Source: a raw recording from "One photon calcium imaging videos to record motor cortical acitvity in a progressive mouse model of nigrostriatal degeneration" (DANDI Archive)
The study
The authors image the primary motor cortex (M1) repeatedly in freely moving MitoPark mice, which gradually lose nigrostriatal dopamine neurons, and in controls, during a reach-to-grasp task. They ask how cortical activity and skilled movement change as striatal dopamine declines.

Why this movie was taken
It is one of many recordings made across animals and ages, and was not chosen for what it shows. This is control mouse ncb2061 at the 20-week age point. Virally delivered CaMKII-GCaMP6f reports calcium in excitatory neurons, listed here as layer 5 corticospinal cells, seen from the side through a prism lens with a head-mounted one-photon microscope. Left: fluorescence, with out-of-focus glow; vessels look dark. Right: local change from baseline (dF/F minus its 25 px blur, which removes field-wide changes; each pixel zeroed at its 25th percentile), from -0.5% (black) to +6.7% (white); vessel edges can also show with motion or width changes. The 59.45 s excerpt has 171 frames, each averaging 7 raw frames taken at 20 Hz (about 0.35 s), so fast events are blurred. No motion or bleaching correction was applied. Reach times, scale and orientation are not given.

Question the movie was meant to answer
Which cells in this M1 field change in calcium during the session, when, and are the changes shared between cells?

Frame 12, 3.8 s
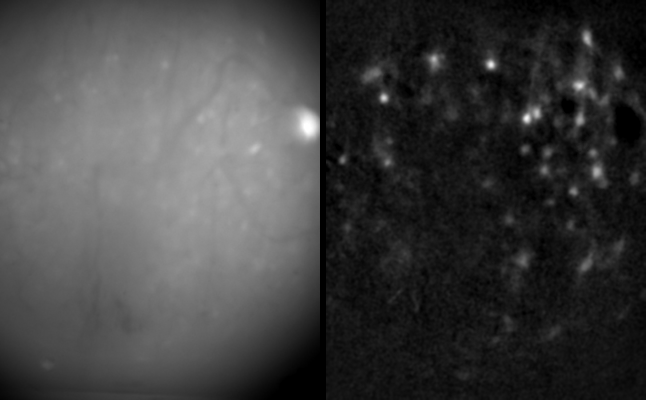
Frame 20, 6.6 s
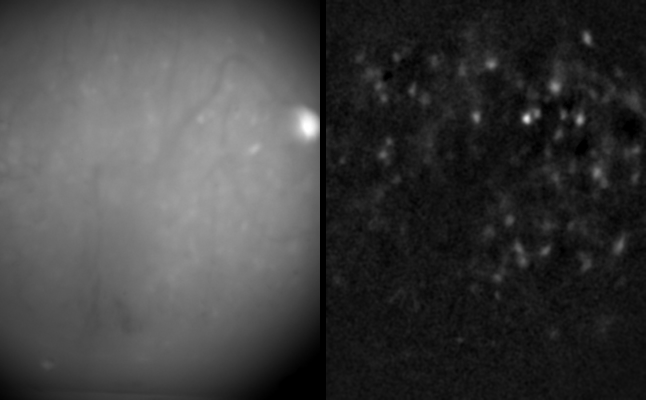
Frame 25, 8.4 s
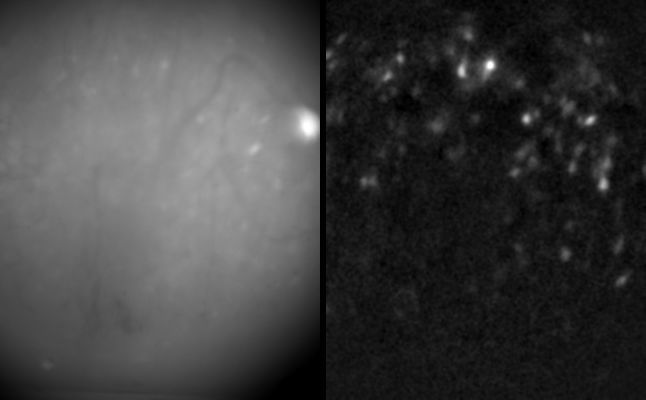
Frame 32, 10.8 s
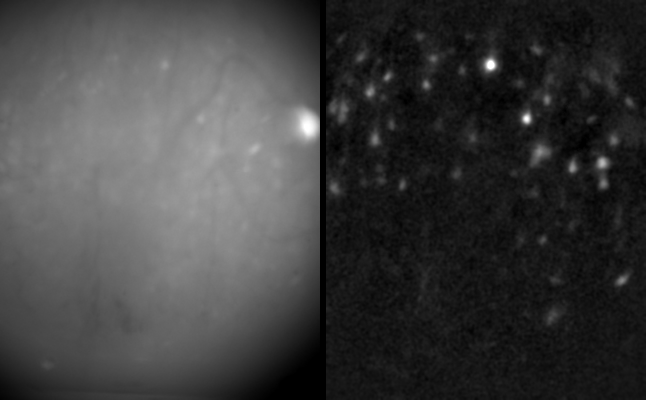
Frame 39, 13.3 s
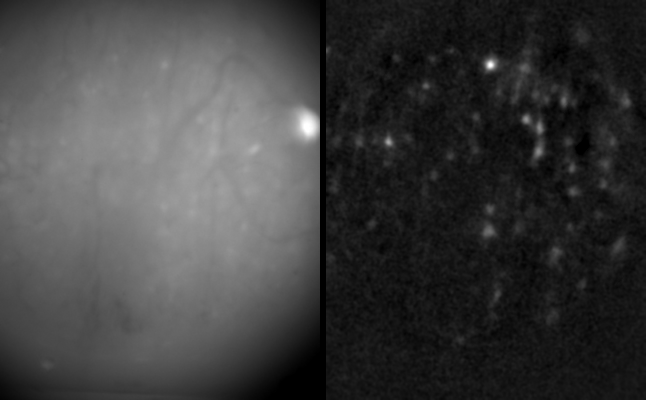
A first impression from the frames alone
A second neuron stays elevated for about 16-18 s and seems to rise and fall with the upper-middle soma. Seen: a compact soma at one fixed position is bright at 3.8, 4.9, 6.6, 8.4, 10.1, 10.8, 11.9, 15.0-16.8, 18.5 and 19.9-20.3 s. It is weaker at 13.3 s and faint by 22 s. The notes describe it separately as one of an 'adjacent pair', a 'lower companion' and the 'upper member of the pair', and call the upper-middle soma exceptional. Both cells weaken near 13-14 s, rebound at 15-17 s and decline after 19 s. They differ at 6.6 s, when this cell is bright and the other is near its low. Known: GCaMP6f decays in well under a few seconds after a short burst, so this duration implies repeated spiking or abnormal calcium handling. Inference: a small sparse subset may share a tonic, state-like drive (posture, waiting, holding) beneath the fast turnover.

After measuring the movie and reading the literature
Two long-lit motor cortex neurons, link unproven
One mouse motor-cortex neuron stayed visibly bright for about 20 seconds through repeated bursts of input, but evidence that it is driven together with a second long-lit neuron is weak, and what are probably the same two cells were active at different times in a clip from two weeks earlier.

What cannot be tested here comes first: no behaviour was available, only one minute was examined, and frames average 0.35 s, so neither a state-like drive nor spike timing can be shown.

The second long-lit neuron is real: one compact soma (B) at one position in 18 of 18 time points, with two separate neighbours that explain the reader's shifting descriptions. Raw and processed panels agree, and motion and focus do not follow it. The raw panel shows the same trace, so background subtraction did not create it. Averaging seven frames blurs bursts and can make them look more continuous. The excerpt cuts off B's start, since it was bright at time zero, and makes early-versus-late changes look like coupling.

B ranks second of 125 regions by time above a fixed level, but by a relative level its run breaks at 14.4 s. Its signal has separate peaks near 4.5, 11.2 and 17.1 s and falls to about a third in between. Slow decay, 2-4.6 s here, fills part of the gaps. Four bursts alone do not suffice: at the 2.8 s decay of its later events, input is needed in 31 of 53 frames, and this count runs from 16 to 42 with the assumed decay. Repeated input is therefore supported; weak continuing input to this cell remains possible. Abnormal calcium handling is unlikely because later events return normally.

The link to the upper-middle soma (A) is weak. The correlation of 0.75 falls to about 0.2 within the reader's window, no better than shifted traces, and B fires twice after A is silent. Burst inputs do coincide three times, with r=0.36 early on (p=0.016) and 0.40 over the clip after population onset is removed. Yet 5% of distant pairs match the early value, and this pair was chosen by eye.

At 18 weeks in the same mouse, probably the same two somata are active at different times (r=-0.40). Positions match within 3.2 px, and 31% of cells match against 4% by chance. This argues against a fixed pair only weakly, because pair correlations hardly persist between the two clips at all (r=0.17 over 686 pairs).

Long runs occur in 3 of 5 other movies by either measure, though not the same three. The nearest opened paper already describes tonic, movement-state changes in layer 5B motor neurons; the source preprint, in the passages read, reports no such pair. What remains is one cell and one unproven pair.

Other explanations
1) Stable sparse subset under shared tonic drive (about 8%): for, slow r=0.986, shared onsets, continuing input to B; against, window r about 0.2, opposite directions near 4 s, B alone at 33 and 44 s, r=-0.40 at 18 weeks. That last test is weak: it is one clip, and over 686 distant matched pairs correlations barely persist (r=0.17; 5 of 20 pairs with r of at least 0.6 keep 0.3).
2) Shared input in this minute only, such as a task bout (about 25%): deconvolved p=0.006-0.065, but the pair was chosen after viewing and 5% of distant pairs equal it early on. Needs paw and posture video, which is not available.
3) Abnormal calcium handling (about 5%): against, B returns to baseline with decay like its neighbours; for, the slow 6.1 s fall after 4.5 s (A shows it too, 6.1 s).
4) Different overlapping cells in turn (about 3%): against, B's centre is fixed and lit when both neighbours are dim (10-12 s, 18.5-20 s). CNMF-E was not run.
5) Motion, focus or display (under 3%): checks.

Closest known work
Nearest: PMC4451462 (opened, passages): layer 5B M1 neurons in awake mice are tonically depolarised or suppressed during movement, and it cites abrupt, sustained firing changes; differs in being patch clamp with behaviour known. PMC13252005 (source, opened in parts): same dataset, pooled correlations, no duration or single-pair analysis. PMC12192352 (opened, passages): GCaMP6f in deep-layer macaque motor cortex, pair synchrony tested against circular shifts, unrelated to distance. PMC10175564 (opened, passages): mouse corticospinal pair correlations change with training. What is left as new: only this one cell and pair in one clip, with no new principle. Other searches listed nothing closer.

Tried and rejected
Tests that could not be run: alignment to reach or posture, 20 Hz demixed traces, and longer recordings. Tests that came out against my own reading: the four-burst model fails; deconvolution gave zero-input frames in B of 0, 4, 18 and 27 of 52 for tau 1.5, 2.4, 3.2 and 4.5 s; A-B deconvolved correlation survives removal of population onset (0.40) and is 0.61-0.40 over those tau values, A being B's second to fifth best partner. Tests against the link: detrended r=0.20, p=0.11; first 25 s 0.16, p=0.26; derivative 0.16, p=0.13. Whole-clip r=0.75 and slow r=0.986 pass circular shifts at the floor (p=0.007), but that null is invalid for one early-to-late step. Rejected as causes: motion, focus, brightness, repeated frames. A's fit over 0-6.7 s hit its bound and was not used. A check stopped on a plotting error and was rerun in a check.

